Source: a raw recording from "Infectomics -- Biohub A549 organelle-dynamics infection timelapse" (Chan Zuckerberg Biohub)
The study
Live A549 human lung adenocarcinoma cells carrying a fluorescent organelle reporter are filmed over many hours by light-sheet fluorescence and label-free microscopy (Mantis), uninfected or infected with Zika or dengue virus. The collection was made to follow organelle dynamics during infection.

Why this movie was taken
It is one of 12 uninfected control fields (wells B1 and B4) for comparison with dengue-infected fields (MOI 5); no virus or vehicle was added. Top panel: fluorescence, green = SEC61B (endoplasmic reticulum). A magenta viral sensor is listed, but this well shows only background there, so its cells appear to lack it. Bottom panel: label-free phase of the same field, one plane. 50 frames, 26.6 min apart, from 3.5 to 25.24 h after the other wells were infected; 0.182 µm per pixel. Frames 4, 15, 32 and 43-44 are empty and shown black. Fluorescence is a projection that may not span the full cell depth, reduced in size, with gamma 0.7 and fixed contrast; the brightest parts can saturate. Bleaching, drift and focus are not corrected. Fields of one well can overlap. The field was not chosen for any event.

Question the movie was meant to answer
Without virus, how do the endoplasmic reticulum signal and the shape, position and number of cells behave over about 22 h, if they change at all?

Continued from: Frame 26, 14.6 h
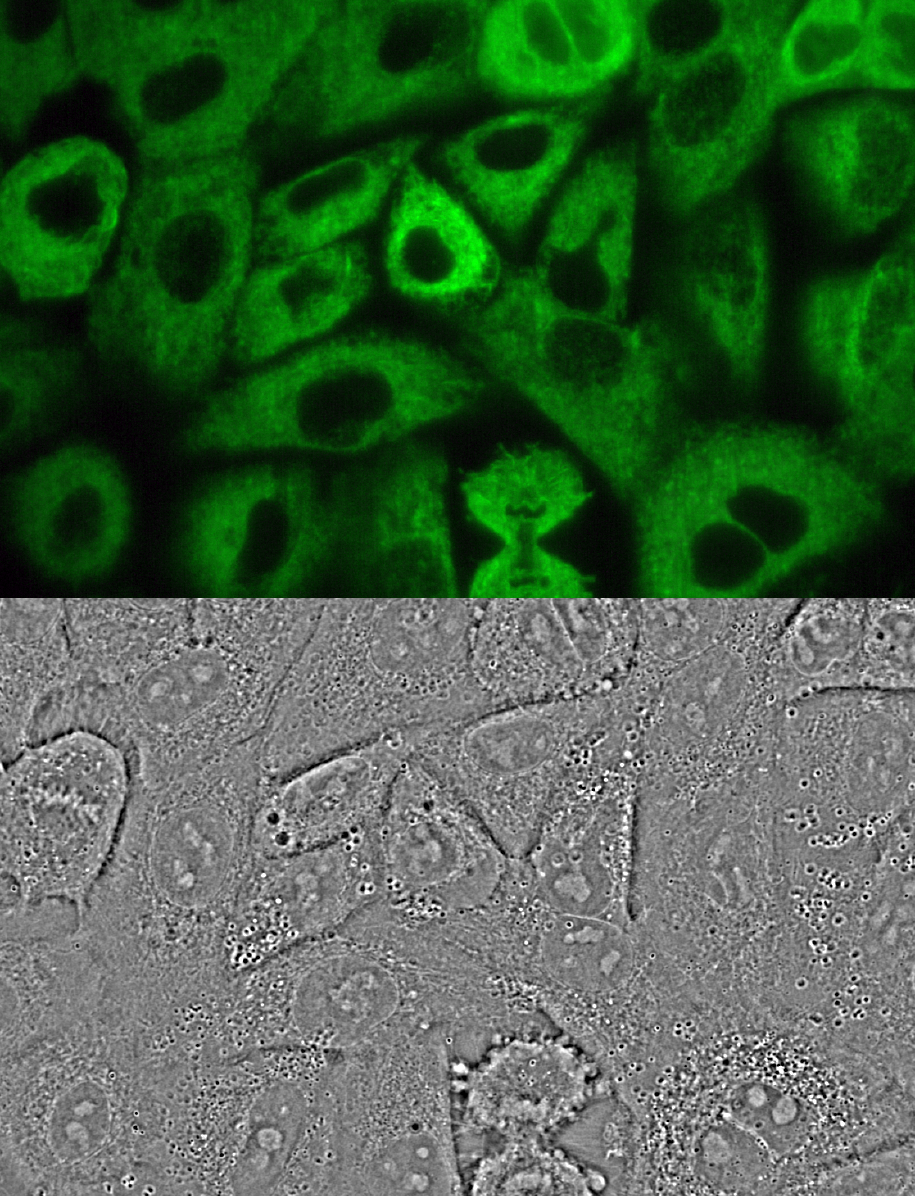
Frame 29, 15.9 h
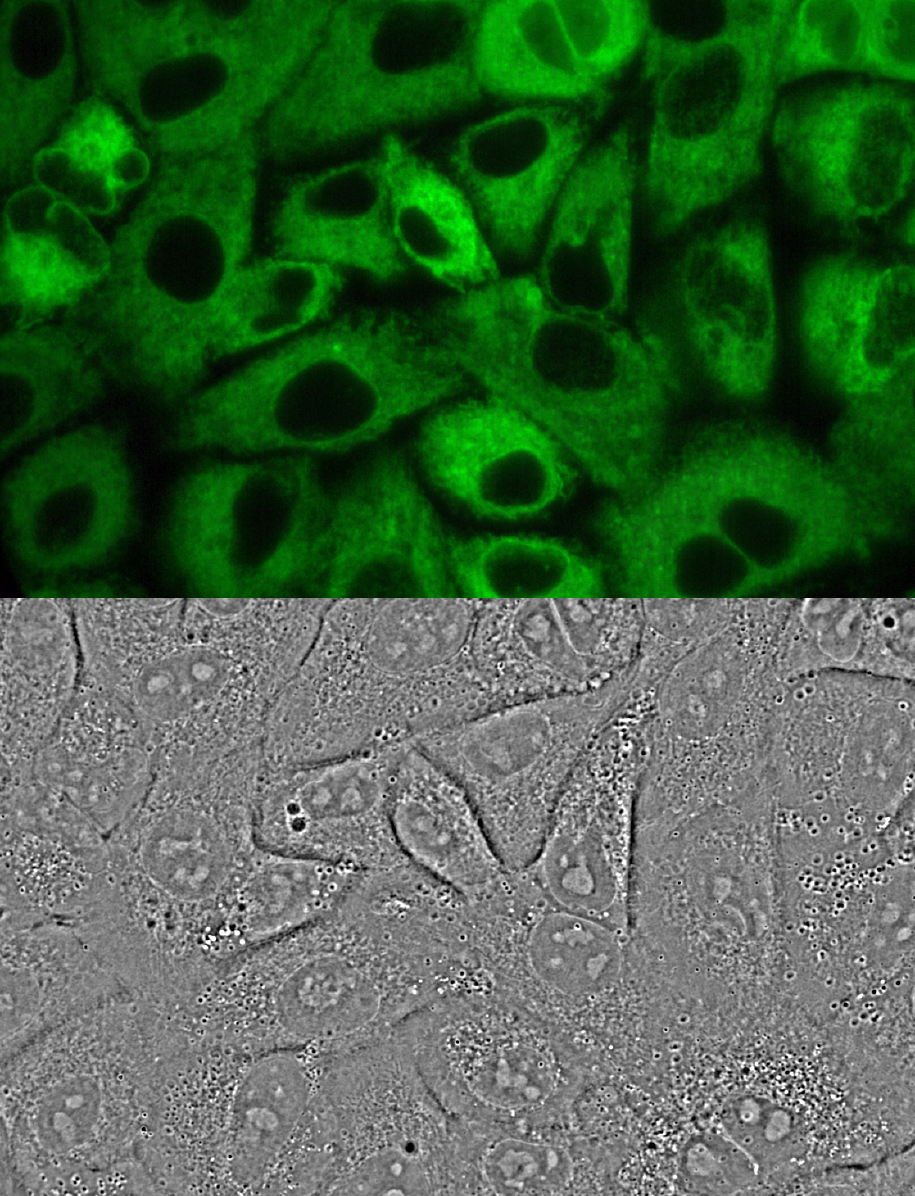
Both mitoses are finished, adding two cells, but their daughters rebuild nuclei differently. The lower-central pair had flattened and excluded SEC61B from narrow nuclei by 15.0 h; the lower daughter also had a small separate ER-free zone, which joined its main nucleus by 15.5 h. Both nuclei were smooth ovals by 15.9 h, with nucleolus-like bodies visible in phase, as expected when chromatin decondenses and the envelope expands. The upper daughter's dense ER lies on the side away from its sister.

The left cell had also divided by 15.0 h, supporting the metaphase reading, and its daughters quickly lost their strong phase edges. Yet from 15.5 h both have lobed nuclei outlined by SEC61B, and the upper one has a small round compartment beside its main nucleus. Uneven envelope closure around loosely gathered or lagging chromosomes could explain this; lagging chromosomes are a known source of micronuclei (PMC7289584), but none is visible here. The early right-hand pair also passed through two-lobed nuclei at 4.4 h and then rounded, so a transient stage is equally possible.

The slower sister narrows and its nucleus elongates with it, while its left neighbour broadens, so interphase nuclear shape probably follows cell shape. The small lobe in its right neighbour has largely receded, further weakening the micronucleus reading there.

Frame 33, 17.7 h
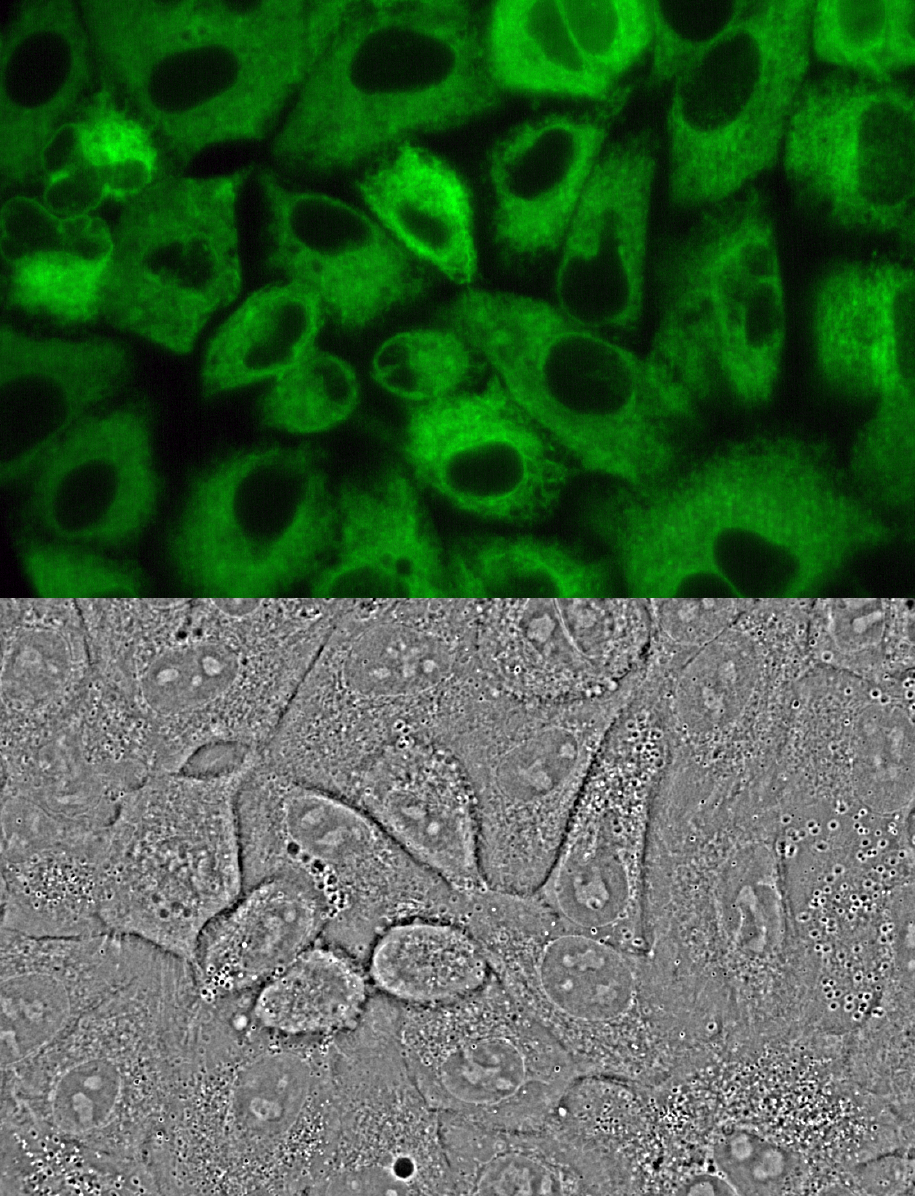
Division resumes: one spread cell completes mitosis and its left neighbour enters it. The large central cell kept a smooth nuclear void at 16.4 h. By 16.8 h it had contracted, and SEC61B-positive strands crossed its irregular central clearing, as expected when the envelope breaks down and merges into the ER. By 17.7 h two small, phase-bright cells sit in its place, almost certainly its daughters, with ER-free zones facing each other; strands still cross the right daughter's zone, so its nucleus is probably still being organized.

The left neighbour, whose nucleus held the SEC61B ring hours earlier, had a rounded nucleus at 16.8 h but is now angular, with a ragged void and no distinct nucleoli, probably prometaphase. As it contracted, a lens-shaped gap opened beside it, showing how mitotic retraction locally reopens crowded substrate. The small cell between the two has become thicker but keeps an intact, slightly indented nucleus, so lost neighbour contact may explain its shape.

The earlier left daughters now contain several SEC61B-lined compartments, more than at 15.9 h. Lasting beyond two hours favours faulty nuclear reassembly over a brief stage of recovery, without excluding slow recovery.

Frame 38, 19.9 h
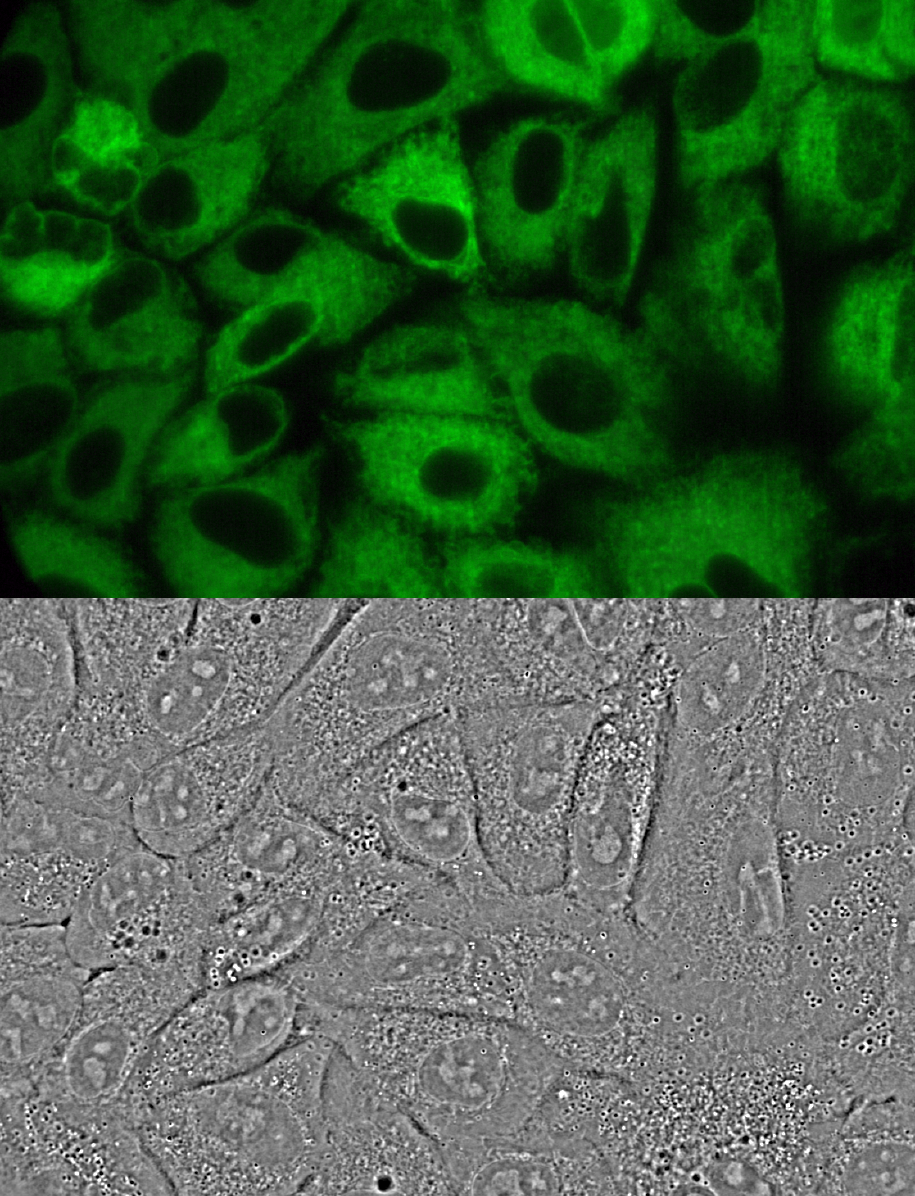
Mitosis gives way to nuclear rebuilding and respreading. The left neighbour, read as prometaphase at 17.7 h, had become two small, phase-bright daughters by 18.1 h. Their thin clearings widened into ER-free nuclei by 18.6 h as they flattened, and the lens-shaped gap beside them narrowed to a sliver by 18.6 h and closed by 19.0 h, so space opened by mitotic retraction is quickly refilled.

The central daughters spread apart from a phase-bright contact, probably the midbody bridge. Each kept its nucleus on the sister-facing side and dense ER opposite, as in earlier pairs. The right daughter flattened faster, and its strand-crossed zone became one envelope-bounded nucleus by 19.0 h. Its later hazy void probably reflects ER over or under the nucleus, since phase still shows an oval nucleus.

The thick cell between the divisions flattened by 19.5 h without losing its envelope, supporting a response to its neighbours over mitotic entry. The left pair's lobed nuclei have now lasted over four hours, strengthening the case for a lasting defect in nuclear assembly.

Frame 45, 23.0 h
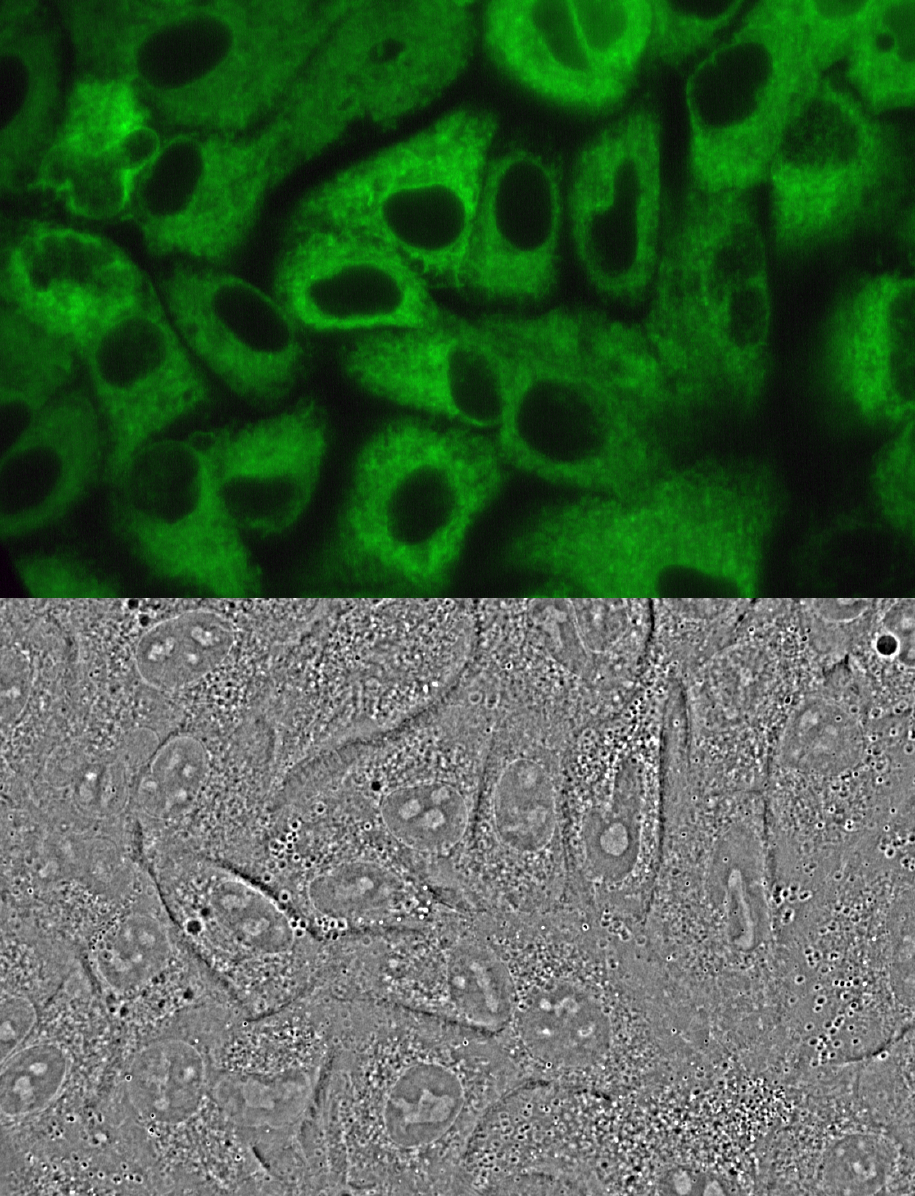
Another cell completes mitosis within an hour, while two interphase neighbours change places. The lower-left cell had a smooth nuclear void at 19.9 h. By 20.4 h it had contracted and SEC61B filled the void, as expected once the envelope breaks down, and by 20.8 h it was two blebbing, phase-bright daughters. The upper daughter had a crescent-shaped nucleus enclosed by ER at 21.2 h and is spread by 23.0 h, its nucleus wider.

Above them, one of two adjacent cells probably moved past the other. Its nucleus, ringed by dense ER, travelled about 15 µm between 20.8 and 21.2 h, toward the side where its own cytoplasm was broadest, while its neighbour's moved only about 4 µm. Crowded cells therefore remain motile, and a nucleus can be repositioned quickly within its cell.

The spread cell at the top kept a large, smooth nuclear void until at least 21.7 h but at 23.0 h shows only a small clearing and no clear nucleus in phase. It may be entering mitosis, or its nucleus may have moved out of focus.

The left pair still has several compartments after more than seven hours, further supporting a lasting nuclear defect.

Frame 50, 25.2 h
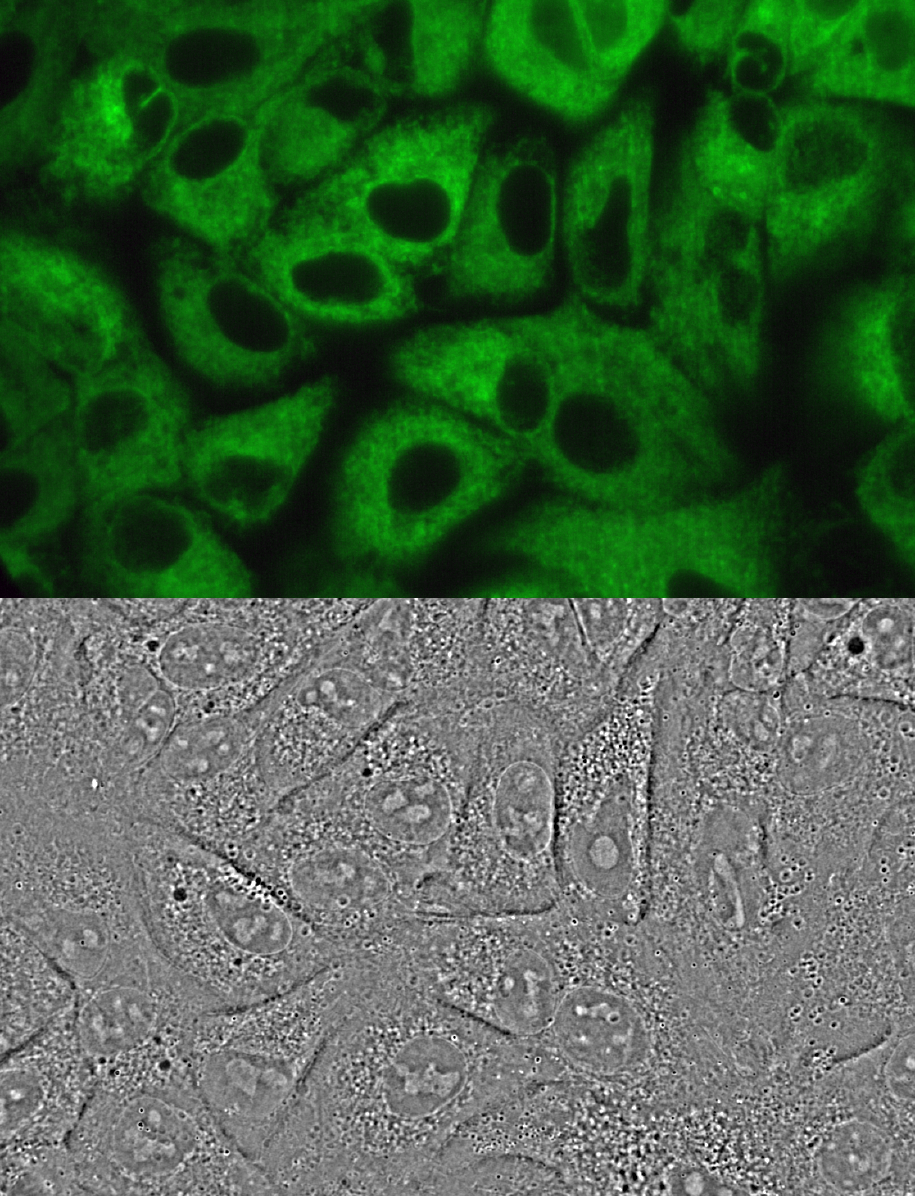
Mitosis continues to the last hours, with two more divisions. The spread top cell with no clear nucleus at 23.0 h was entering mitosis, not out of focus: by 23.5 h it had become two phase-bright spheres, each with a bar-shaped chromatin zone. Both flattened by 23.9 h, but their nuclei are not yet smooth: at 24.8 h one narrows at a waist between two lobes, and at 25.2 h both remain irregular and close together.

The upper-right cell still had a bounded nuclear void at 23.0 h, but with a creased edge and no clear nucleoli in phase, as in prophase. It contracted by 23.5 h and was two daughters by 23.9 h. The lower one now has a compact nucleus, but SEC61B-positive strands divide its sister's. Incomplete nuclear reassembly is likely; it is too early to call it a defect. Two cells cut by the field edges also rounded up from 23.5 h, probably entering mitosis.

The left pair's upper cell still has SEC61B-partitioned nuclear compartments almost ten hours after division, whereas the lower cell's are hard to resolve. Between the bright pair's nuclei, an ER-poor cleft reaches the outline at 24.8 h beside a sharp line in phase, which favours two pressed cells over failed cytokinesis. Division and migration alone thus reshaped ER throughout, so these nuclear abnormalities cannot by themselves be taken as viral effects.

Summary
A549 cells keep one continuous ER that also forms the nuclear envelope, and each division dismantles and rebuilds it. In repeated cases a spread cell contracts, loses its smooth SEC61B-free nucleus and becomes two daughters within about an hour. Both daughters inherit ER; the furrow at 14.6 h shows ER in both halves and the neck. Chromatin-filled gaps then widen into nuclei as most daughters flatten, usually within one to two hours. Several nuclei pass through a two-lobed shape before rounding (the right-hand pair at 4.4 h).

Eleven divisions were followed, in clusters: 4.4-8.4 h, 14.6-15.0 h, 17.7-18.1 h, and 20.8-23.9 h; two more cells rounded at the field edges at 23.5 h. Cells also spread and migrated, steadily covering the bare substrate in view from about 1,500 µm² at 3.5 h to about 60 µm² at 11.9 h. Mitotic contraction reopened a small gap at 17.7 h, which closed by 19.0 h. Interphase nuclei changed shape with their cells, often reversibly. Not every nucleus was rebuilt cleanly: the left pair, born by 15.0 h from a cell whose nucleus was itself often indented, had compartmented nuclei. No cell was seen to die.

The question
This movie answers the question partly. Without virus, cell shape, position and ER distribution change continually, mainly through mitosis (14.6, 17.7 h), respreading and migration (compare 3.5 and 14.6 h). ER remains dense around nuclei and thinner outward, and no lasting, population-wide reorganization appears; puncta in one cell at 3.5 h faded by 5.7 h. Divisions add cells, but movement across field edges prevents a net growth rate from being read directly. Median SEC61B signal over cell areas fell by about a third by 14-15.5 h and then stayed nearly level. Three other control fields, from two wells, fell by 20-28% over the same hours. A decline shared by all controls points to bleaching or to cells spreading and thinning rather than to an event in this field; a true change in ER amount is unresolved. One control field also cannot show what infection changes.

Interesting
1. The left daughters rebuilt lobed nuclei divided by SEC61B-lined boundaries (17.7 h), and the upper cell's remained at 25.2 h. Faulty envelope assembly or chromosome missegregation is possible. In another control field of this well, one cell with a similarly divided nucleus at 3.5-5.7 h had a single nucleus by 7.5 h, whereas its neighbour kept separate compartments to 14.6 h. Such nuclei therefore arise without virus and sometimes resolve. I am confident of the persistence, less so of the cause. Film chromatin and lamin markers together, then test chromosome content.

2. The bright pair's nuclei stay side by side, separated by a thin SEC61B-positive line (14.6-25.2 h). They were two spheres parted by a cleft at 4.4 h, and an ER-poor cleft with a matching phase line reappears between them at 24.8 h. Two tightly joined cells now seem likelier than a binucleate cell from failed cytokinesis, but I am moderately unsure. A plasma-membrane marker, or photobleaching cytoplasm on one side, would separate these.

3. Several daughter pairs kept nuclei near the sister and dense ER on the far side (7.0, 15.9, 19.9 h). Division may set early polarity, with ER following the spreading edge. The pattern is fairly clear, the mechanism a guess. Measure it across many divisions, with centrosomes labelled and microtubules or actin perturbed.

